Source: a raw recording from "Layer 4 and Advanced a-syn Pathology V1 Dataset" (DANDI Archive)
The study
Alpha-synuclein preformed fibrils, which seed Lewy-like aggregates, were injected into mouse primary visual cortex (V1), and neuronal calcium was imaged there in vivo: layer 4 at 3-6 months after injection, and another mouse line at an advanced stage.

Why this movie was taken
It is one of many runs collected to follow V1 activity; it was not chosen for its content. Live Scnn1a-Cre:GCaMP8s mouse, 3 months after injection; the file does not say whether it got fibrils or was a control. The run is labelled DG, read as drifting gratings; stimulus times are not stored. Two-photon GCaMP8s, mainly in layer 4 excitatory neurons, brightens when they fire and does not label aggregates. Left: fluorescence, fixed contrast. Right: same field, dF/F above each pixel's 30th percentile in this clip, 0% (black) to +126% (white), more smoothed, dim pixels damped; decreases are not shown, fine speckle is noise and embossed edges are motion. Raw rate 10 Hz, 4 frames averaged, so 0.4 s per frame; 150 frames, 0-59.6 s of clip time, from raw frames 86-685 of 1500. Rigidly aligned; bleaching not corrected. Scale not recorded; the view may be rotated or mirrored.

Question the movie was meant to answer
Which labelled cells change in brightness during the visual stimulation run, when, how strongly, and how far together or independently?

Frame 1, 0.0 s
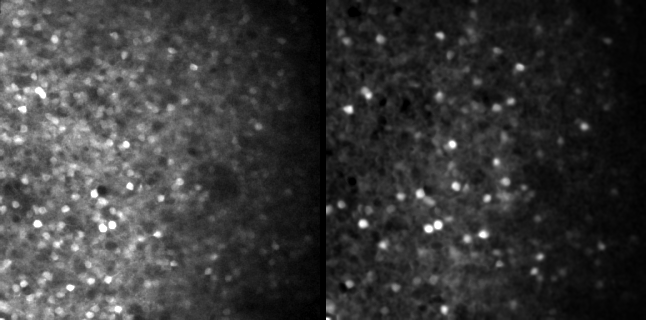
These are layer 4 neurons of mouse V1, mostly excitatory cells that receive visual input from the thalamus and from one another and pass it on, mainly to layer 2/3. When such a cell fires, voltage-gated channels admit calcium, GCaMP8s binds it and brightens, then dims over a fraction of a second or longer as calcium is cleared, so each soma reports recent spiking. In mouse V1, many cells prefer particular grating orientations or directions, so successive gratings should recruit different subsets. The run probes how this population fires three months into the study; whether this mouse received fibrils is unknown, and aggregates are invisible here.

The network is already active as the clip opens, 8.6 s into the recording. A few dozen scattered somata stand well above their own baselines, including two neighbours that are both near the top of the scale, while most labelled cells do not stand out. The neuropil, mixing dendrites, axons and out-of-focus cells, is raised too, by about 20% across the well-labelled part, so many processes are active together beneath the strongly firing few. This pattern fits a selective subset responding to a grating on top of shared input, but spontaneous firing is equally possible without stimulus times. Dark round gaps are probably unlabelled cells or vessels, and the dim flank probably reflects weaker expression or optical access rather than silent neurons.

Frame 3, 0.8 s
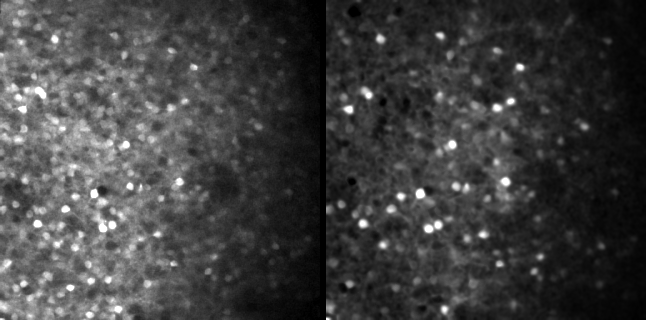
The active layer 4 subset is growing: over 0.8 s many neurons raise their firing together, and very few slow down. A neighbouring pair on the side nearer the dim flank, a cell beside the large dark gap, and several cells near the lower centre climb steadily across both 0.4 s steps, so they are probably firing repeatedly and adding calcium faster than it is cleared. Some fifty cells rise by a tenth or more of their baseline over this interval, while only a handful fall by as much, and these ease without becoming weak, as expected when spiking slows and calcium is pumped out. The two bright neighbours noted earlier stay high.

The rise is largely shared but not uniform: in one close pair a cell eases as the other nearly doubles its signal, which argues against a simple brightness artefact. The neuropil rises from about 20% to 26% above baseline, perhaps from greater local or incoming axonal activity. A grating drifting through these cells' preferences could drive this recruitment, but spontaneous activity could too.

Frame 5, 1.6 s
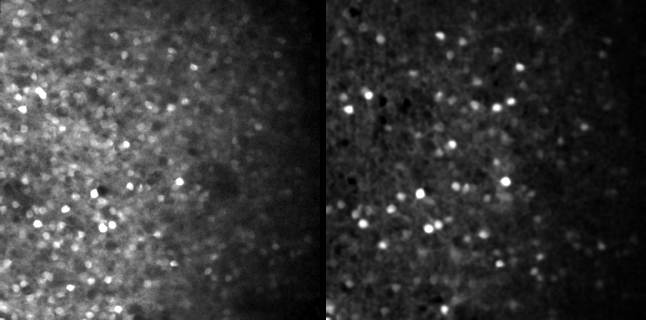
The layer 4 population is quietening after its brief rise, while a small core of neurons stays active. The neuropil signal drops back over both 0.4 s steps, and many somata dim with it: one strong cell near the upper edge loses about a third of its signal, and the recently recruited pair nearer the dim flank eases slightly but stays bright. Less firing among local axons and dendrites, or weaker thalamic input, would lower both signals as calcium is cleared.

The decline is not uniform. The cell beside the large dark gap stays near the top of the scale, so it is probably still spiking, although clipping could hide a partial fall. Of two bright neighbours in the lower field, one holds while the other eases, and a few weak cells in the upper field brighten slightly. These differences argue against a simple focus or brightness change. A waning grating response or a passing spontaneous fluctuation could explain the shared part.

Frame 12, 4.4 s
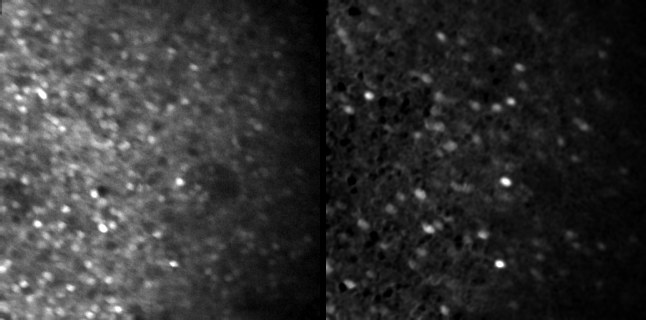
The active layer 4 subset keeps turning over slowly, and then the brain moves as shared activity drops. From 1.6 to 3.6 s, a soma in the middle of the field dims, as expected when firing slows and calcium is cleared. A cell toward the dim flank brightens by 2.4 s and a neighbour follows by 3.2 s, while a soma near the lower margin also rises. The cell beside the large dark gap stays near the top of the scale, so it is probably still spiking. These offset, opposite changes point to partly independent firing.

At 4.0-4.4 s somata stretch along one shared direction and their edges become embossed, so tissue displacement spreads or shifts individual signals. The animal probably moved, though no behaviour is recorded here. Sideways shift alone, however, should not lower the average over the whole field, which falls by about 8%, so neuropil and many somata are probably losing activity as well, unless the tissue also moved in depth. The gap-side cell and another in the lower field remain bright through the smear, supporting continued activity there; how far each of the others drops is unresolved.

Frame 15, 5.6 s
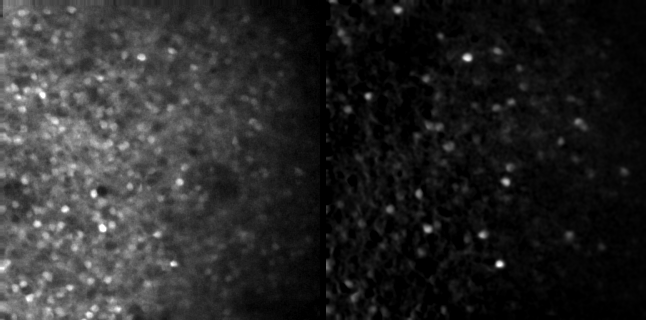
The layer 4 population becomes much sparser as shared activity keeps falling, with a few neurons newly recruited. Most of the strong somata of the first seconds are now weak, and the field-average fluorescence drops by nearly a tenth between 4.4 and 5.6 s. One upper-field soma is weak at 4.4 s, clear at 4.8-5.2 s and near the top of the scale by 5.2-5.6 s. It keeps climbing as most others fade and the smear lessens, so motion is an unlikely cause; it probably fired repeatedly, loading calcium faster than clearance. A neighbour of the gap-side cell also appears by 5.2 s, then weakens, consistent with a briefer burst.

The gap-side cell itself eases but stays bright, probably as its firing slows, while the lower-field cell holds near the top. An upper-margin soma brightens sharply at 5.6 s, but there tissue shift could contribute, because small displacements continue.

The neuropil signal falls most at 5.6 s, probably through reduced local or incoming axonal activity, although a focus change could contribute. Individual cells rising against that fall again suggests selective recruitment, whether grating-driven or spontaneous.

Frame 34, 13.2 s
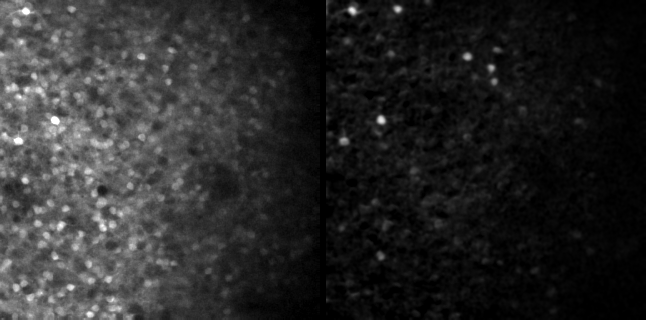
The active layer 4 subset is largely replaced over these 7.6 s. The gap-side and lower-field cells weaken by 8.0 s and are near baseline by 10.8 s, as are several cells toward the dim flank, as expected when spiking slows and calcium is cleared. Meanwhile a cell in the brighter half and one in an upper corner stand out by 9.6 s and stay high to 13.2 s. GCaMP8s normally decays much faster than that, so they are probably firing repeatedly.

The upper-field soma falls from its peak until 10.8 s, then partly recovers, suggesting renewed spiking. In a close pair beside it, one cell appears first, by 8.0 s, while the other is strongest only at 13.2 s, so they are not driven in lockstep. The upper-margin soma remains bright throughout, making tissue shift an unlikely full explanation for its earlier rise.

Movement blurs 9.6 s, and a small focus change could contribute, but the staggered timing favours changing recruitment, either by successive gratings or spontaneously.

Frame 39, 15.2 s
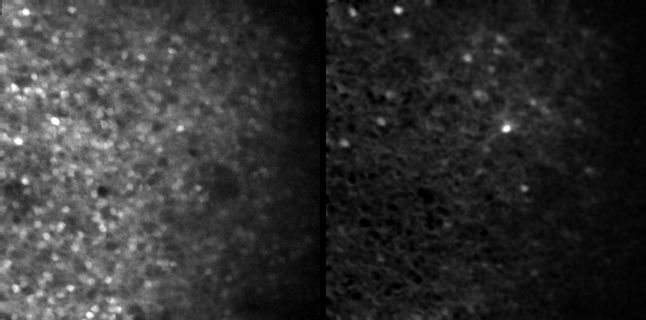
The active set changes hands again, this time as neuropil activity rises. The brighter-half cell, the upper-corner cell and the close pair all dim, mostly after 14.0 s and over several 0.4 s steps, so their firing has probably slowed and calcium is being cleared. The upper-margin soma stays bright, so the drop is not universal.

From 14.4 s the neuropil brightens, first most clearly around the middle and upper field. There a mid-field neuron goes from a diffuse patch at 14.4 s to a distinct soma at 14.8 s and near the top of the scale by 15.2 s, probably from a burst of spikes. A faint process, probably a dendrite, and a surrounding haze brighten with it. A weaker cell beside the large dark gap appears at 14.8 s and holds.

Many other cell bodies stay dark within the raised neuropil, suggesting shared axonal or dendritic activity without widespread somatic firing. A new grating or spontaneous input could drive this, though slight focus drift could contribute.

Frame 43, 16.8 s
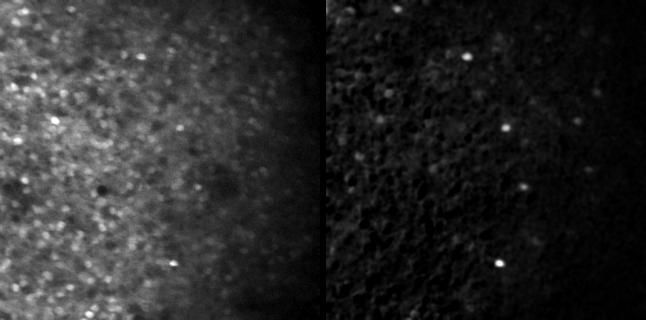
Layer 4 activity narrows to a few strongly firing neurons as the shared neuropil signal ebbs. The neuropil is still raised at 15.6 s, then declines to its low at 16.8 s, probably as local or thalamic axonal activity wanes. The sharpest last step comes with embossed edges, so tissue movement may exaggerate it. Two neighbours toward the dim flank are brightest around 15.2-15.6 s and fade with it.

Individual somata follow their own courses. An upper-field neuron climbs to near the top of the scale by 16.4 s, as expected from repeated spiking, then eases at 16.8 s but stays bright. A lower-field neuron is weak at 16.0 s but near the top by 16.4 s, probably from an abrupt burst; it stays high at 16.8 s, so motion alone is unlikely. The mid-field neuron outlasts the neuropil peak, then eases, and its surrounding haze and process fade, consistent with calcium clearance. This staggering suggests selective recruitment without a shared surge, grating-driven or spontaneous.

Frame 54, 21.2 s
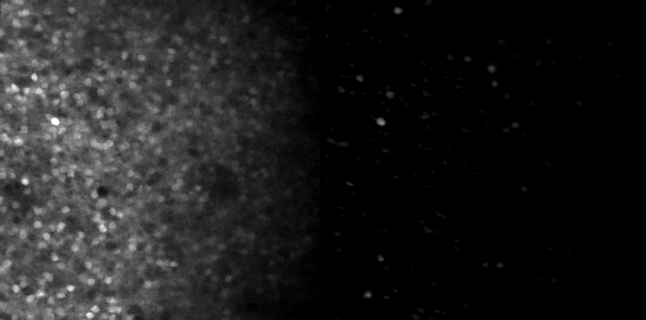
Layer 4 activity passes from one small group of neurons to another while overall firing stays sparse. The upper-field and mid-field neurons fade over successive frames from 16.8 s, and the lower-field neuron stays bright to 18.4 s before dropping by 19.2 s, so each probably slowed its firing at a different time and then cleared its calcium.

As they decline, a brighter-half cell rises by 17.6 s and stays elevated to 21.2 s, too long for one brief burst. A lower-corner cell jumps near the top of the scale at 18.4 s, then falls over the next few seconds, as a strong burst followed by weaker spiking would do. Several upper-field cells join more modestly at 18.4 s. Of two close neighbours there, one fades while the other appears by 20.4 s, again arguing for separate drive.

The neuropil's slight rise at 20.4 s and near-disappearance at 21.2 s are ambiguous: embossed edges and a darker flank suggest movement or focus change, so this is not evidence of network silence.

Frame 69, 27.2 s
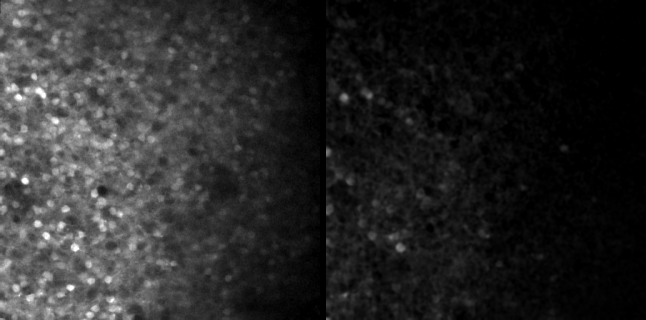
Layer 4 goes quiet, then shows two neuropil rises, each with only a few active neurons. By 22.0-22.4 s most somata are near baseline and have regained their round outlines, so unlike at 21.2 s the quiet is probably a real lull. The brighter-half cell fades as its firing slows and calcium is cleared.

Neuropil is raised at 23.2-23.6 s, sags with one small rebound at 24.8 s, reaches a low at 25.6-26.0 s, then rises again at 26.4 s, first mainly in the lower middle field, and further at 27.2 s. Two lower-field neighbours peak with the first rise at 23.6 s and then fade as it ebbs, fitting a brief burst carried by the same input. A soma near a gap in the brighter half stays weakly raised from 23.2 s and brightens by 26.8 s, probably firing repeatedly. During the second rise, one lower-field cell is bright by 26.8 s and its neighbour by 27.2 s, when two upper-field cells also stand out.

Many somata stay dark within the raised neuropil, fitting shared axonal or dendritic input that drives few cells to spike. Successive gratings, arousal or spontaneous activity could supply it; a focus shift may contribute.

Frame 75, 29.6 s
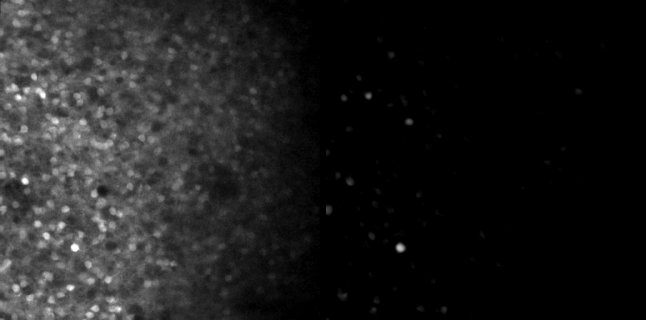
A few layer 4 neurons keep firing while the shared neuropil activity drains away. The lower-field neuron that joined by 27.2 s brightens to a peak near +100% at 29.2 s, so it is probably spiking repeatedly with calcium entry outpacing clearance, then loses about a quarter of that by 29.6 s while remaining the brightest soma. Of the two upper-field cells, one fades from about 28.4 s while the other holds. Another soma below them climbs to 29.2 s, and a cell in the dim flank appears at 28.4 s, then weakens by 29.6 s as another flank cell fades.

The neuropil stays raised until about 28.4 s, ebbs, then falls steeply at 29.2-29.6 s, consistent with waning local or thalamic axonal input. Raw fluorescence falls by a similar fraction, a little over a tenth, in labelled tissue and flank, as either diffuse neuropil light or an optical change would produce; blackness here means at or below baseline, not silence. The surviving somata suggest selective firing that outlasts the shared activity, as a preferred grating or spontaneous recurrent drive could produce.

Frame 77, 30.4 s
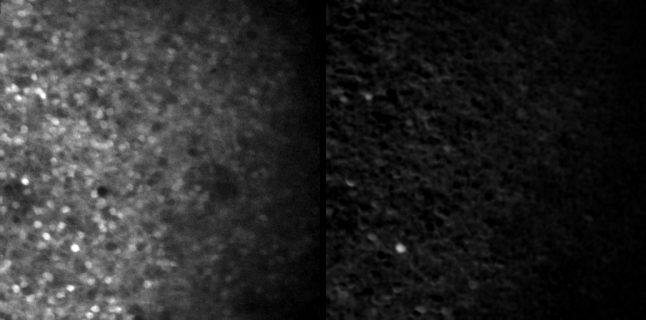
Layer 4 firing continues to wane until 30.0 s, and then shared fluorescence jumps as the brain moves. In that first 0.4 s step the neuropil stays at or below baseline, most weak somata fade, and the upper-field cell and the soma below it dim, as expected when spiking slows and calcium is cleared. The lower-field neuron eases only slightly and is still bright at 30.4 s, so it has probably kept firing for over three seconds.

At 30.4 s the neuropil rises everywhere, even in the dim flank, while cell edges are embossed and the gap-side soma is reduced to a crescent. A small sideways shift explains the embossing but not a rise of about a fifth in the whole field's average fluorescence, so a broad increase in axonal or dendritic activity is likely, though a depth shift could add to it. Movement and arousal raise V1 activity in other mouse studies. Because few somata brighten distinctly, this single frame does not show a somatic population surge, and the apparent loss of the soma below the upper-field cell is unresolved.

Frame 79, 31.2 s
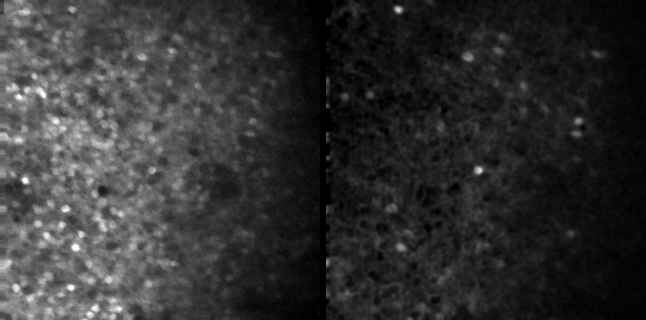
A new group of layer 4 neurons is being recruited, on top of neuropil activity that keeps building and roughly doubles its rise, most strongly toward the dim flank. The upper-margin soma appears by 30.8 s and is well up the scale at 31.2 s. A mid-field neuron goes from a faint patch to near the top in that last 0.4 s step, probably from a burst of spikes. Several upper-field cells and two close neighbours in the dim flank also stand out. Meanwhile, the lower-field neuron drops by 30.8 s and then levels off, as its firing probably slows and calcium is cleared, and the gap-side soma fades to near the surrounding level.

Movement continues, so a depth shift could bring some cells into focus, but compact somata brightening while others fade favour real recruitment for the strongest cells. The neuropil rise now outlasts the worst embossing, strengthening the case for genuine axonal input. A new grating, movement-linked arousal or spontaneous activity could drive it. Many somata remain dark within it, so recruitment is still selective.

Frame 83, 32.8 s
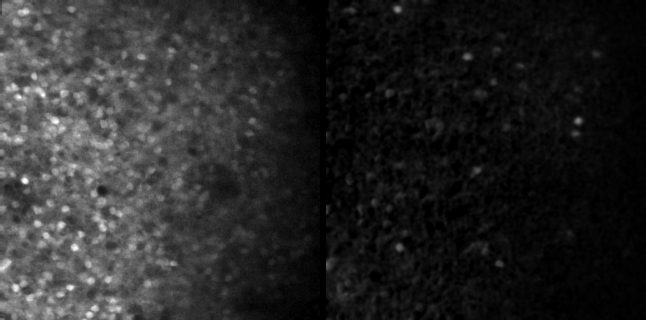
The layer 4 network is settling after its brief recruitment, while a few neurons keep firing on their own schedules. The mid-field neuron is still strong at 31.6 s, then dims stepwise to a weak signal by 32.8 s, as expected when a burst ends or tapers and calcium is cleared. The upper-field cell peaks at 31.6 s before easing, whereas the upper-margin soma holds to 32.0 s and then declines.

In the dim-flank pair, one cell stays bright to 32.8 s as its neighbour weakens, so they are probably not driven in lockstep. The lower-field neuron holds a moderate signal only to 31.6-32.0 s and then falls to about half by 32.8 s, suggesting that its long episode of spiking is ending.

The neuropil stays raised to 32.4 s and ebbs most steeply at the last step, probably as local or thalamic axonal input wanes. Embossing at 31.6 and 32.4 s shows continuing tissue movement, so focus change may contribute. A fading grating response or an ending arousal episode could explain the shared decline.

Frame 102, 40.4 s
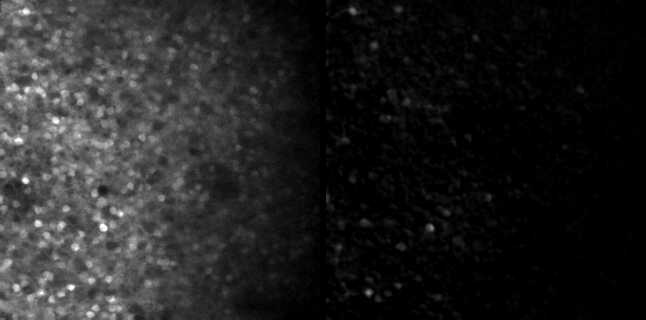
Layer 4 passes through three brief rises of shared activity separated by lulls, while a few neurons fire on separate schedules. The neuropil is low at 33.6 s, peaks near 34.8 s, falls back by 36.0 s, peaks again at 36.8 s, then sinks to about a tenth below baseline by 38.8 s, probably as local or thalamic axonal input builds and is withdrawn. A depth shift or optical change could exaggerate the falls.

A soma at the brighter margin is active by 34.0 s and still raised at 38.0 s, so it is probably spiking repeatedly and is not simply following the shared input. A cell above it is bright by 35.2 s and outlasts a mid-field neuron that peaks only then. The dim-flank pair fades by 35.2 s.

The third rise begins regionally: at 39.2-39.6 s the neuropil lights up in the lower middle field, with a few somata inside it, before spreading more widely by 40.0 s. Small tissue displacement embosses cell edges here but cannot make so local a haze. A lower-corner cell is strong at 39.6-40.0 s, probably from a burst, and a compact soma in the patch still stands out at 40.4 s as the haze ebbs. Retinotopically local grating input or local spontaneous activity could drive this.

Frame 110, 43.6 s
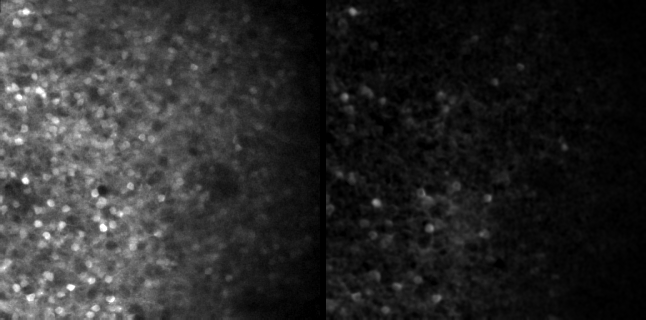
Layer 4 comes out of its lull with neuropil activity that again begins regionally, along with a fresh set of firing neurons. The compact lower-field soma is still bright at 40.8 s, supporting real firing. At 41.6 s nearly everything sinks to about 15% below baseline, flank included; the tissue is holding steady in the plane, so movement does not explain this, and either a shared loss of neuropil activity or a focus or optical change could. That soma is visible again by 42.4 s, within a partial rebound, so its dip may not mean it stopped firing.

By 43.2 s the neuropil rises mainly in the lower middle field, on the near side of the large dark gap, in the same patch that led at 39.6 s, then spreads more widely by 43.6 s. This uneven, repeated onset favours local axonal or dendritic activity over a uniform optical change. A soma on the brighter side, not distinct at 42.4 s, climbs over the last two frames, probably through repeated spiking; the upper-corner soma stays active, and a few upper-field cells join at 43.6 s. Grating-driven thalamic input to one retinotopic region could do this, as could local spontaneous activity.

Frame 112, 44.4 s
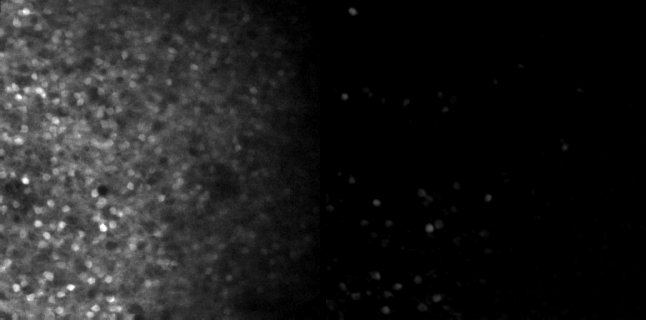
Layer 4's regional neuropil activity subsides, leaving a sparse set of neurons whose calcium is still elevated. At 44.0 s the neuropil signal has mostly gone from the upper field and the dim flank but lingers in the lower middle field, where it began; by 44.4 s it is at or below baseline everywhere. The lingering patch fits local axonal or dendritic activity ending as calcium is cleared. In the last step raw fluorescence falls by about a tenth in both the labelled tissue and the sparsely labelled flank. Such a proportional fall could be diffuse neuropil light waning or a shared optical change, but not a constant detector offset.

The compact lower-middle soma, the brighter-side soma that had been climbing, and the upper-corner soma all stay visible as round, stationary cells, despite the lowered background. They are either still spiking or only partway through clearing calcium; 0.8 s is too short to separate these. No strong new recruitment is evident.

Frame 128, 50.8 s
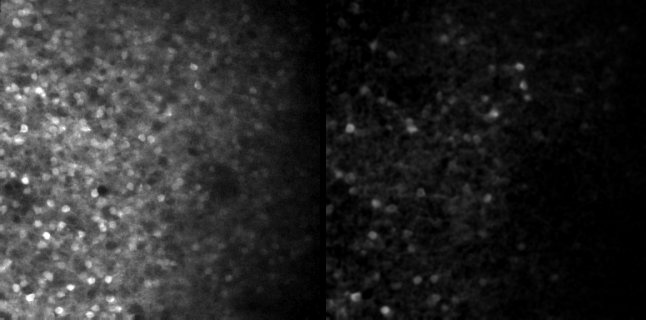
Layer 4 falls into a lull, then recruits neurons during a series of neuropil rises. By 45.6 s the compact lower-middle, brighter-side and upper-corner somata noted at 44.4 s have all dimmed sharply, so they were probably stopping or slowing their firing and clearing calcium. Few cells stand out at 46.4 s.

The neuropil rises from 46.8 s to a peak at 47.2 s, strongest in the lower middle field, with a new set of somata. It drops by 48.4 s, rebounds slightly at 48.8 s, is low again at 49.6 s, and rises at 50.4-50.8 s, this time led by the upper middle field. This change of place favours local axonal activity over a purely optical swing. Two brighter-half neurons remain visible from 47.6 to 50.8 s, suggesting repeated spiking between the rises. A lower-field neuron and its attached process, probably a dendrite, brighten by 48.8-49.6 s, then fade. Toward the dim flank, one upper-field cell is active throughout, but its neighbour stands out only from 50.4 s. Recurring thalamic drive from gratings, or spontaneous fluctuations, could recruit these partly different subsets.

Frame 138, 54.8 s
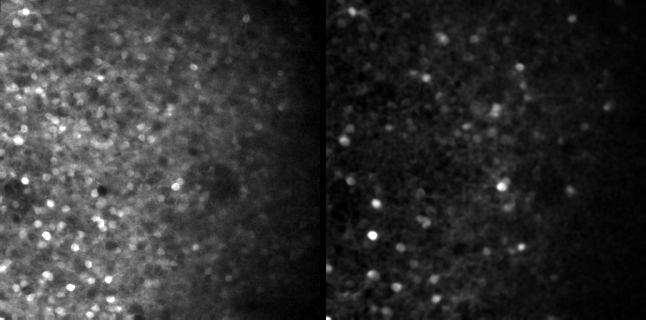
Layer 4 dips briefly, then recruits a larger set of neurons step by step while shared activity climbs. The neuropil sags at 51.2 s and is raised again from 52.0 to 54.0 s, apart from a dip at 52.8 s and a deeper one at 54.4 s. Two neighbours in the brighter lower half take separate courses: one is near the top of the scale by 52.0 s, the other only by 53.6 s. Both remain strong to 54.8 s, so they are probably spiking repeatedly. A small dip in the first at 52.8 s coincides with the field-wide one and may not be a firing pause. A lower-margin neuron peaks at 52.0 s and then declines, as a briefer burst would.

From 52.8 to 54.0 s, upper-field and dim-flank somata join within the raised neuropil, so shared input and selective drive probably act together. Beside the large dark gap, a close pair emerges by 54.0 s; one member is near the top by 54.8 s, probably from a strong burst, while its partner stays moderate. The neuropil jumps by some 17% at 54.8 s, well above its earlier level. A grating engaging preferred cells, or spontaneous recurrent activity, could recruit this group.

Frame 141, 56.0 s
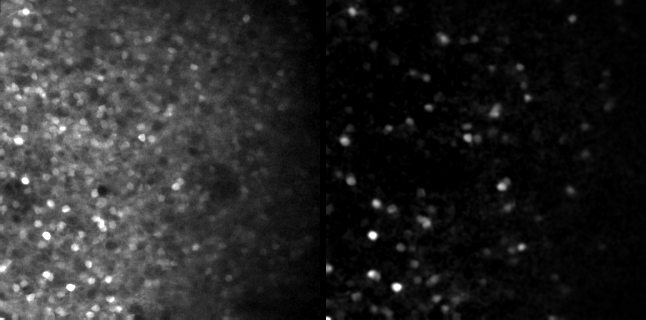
The active layer 4 group is still adding neurons as the shared neuropil activity peaks and then collapses. A mid-field neuron first shows a ring at 55.2 s, as expected of GCaMP largely excluded from the nucleus, and is a strong soma by 55.6 s, probably after a burst. A lower-field neuron climbs from moderate to near the top of the scale by 55.2 s and stays there, suggesting repeated spiking. A cell beside one of the two strong lower-half neighbours emerges more weakly, peaking at 55.6 s.

Of those neighbours, one holds near the top while the other eases; the brighter gap-side cell also dims by 56.0 s, consistent with slower firing and calcium clearance.

The neuropil is strongly raised across the field at 55.2-55.6 s, by roughly 15-25%, then falls to only a few percent at 56.0 s. Waning axonal input could explain this, with much of the light coming from diffuse processes; an optical change could also contribute and exaggerate the small somatic declines. The many surviving round somata show that selective activity outlasts it, whether grating-driven or spontaneous.

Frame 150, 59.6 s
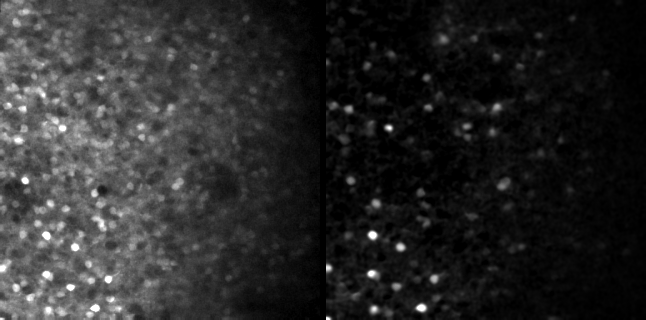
The active layer 4 group is only partly replaced as the clip ends: several neurons wind down, some keep firing and others join in sequence. One strong lower-half neuron stays near the top of the scale throughout, too long for a single burst, while a neighbour below it drops by 56.8 s. That frame is dark almost everywhere, so some of its dimming may be optical. In a close mid-field pair, one cell dims as its partner brightens until 58.4 s, arguing for separate drive. An upper-field neuron nearer the dim flank surges from weak at 56.8 s to near the top by 58.0 s, probably from a strong burst, then declines.

A lower-field neuron climbs from 57.2 to 58.4 s, probably as repeated spikes load calcium, then loses about a quarter of its signal. A ring-shaped soma beside the small dark gap rises with it but fades by 59.2 s. Meanwhile the cell beside the large dark gap gradually dims. Late recruits are a lower-margin neuron, strong by 59.2 s, and a brighter-half neuron that brightens sharply at 59.6 s.

The neuropil recovers only partly, so this staggered turnover again looks selective and largely independent, whether grating-driven or spontaneous.

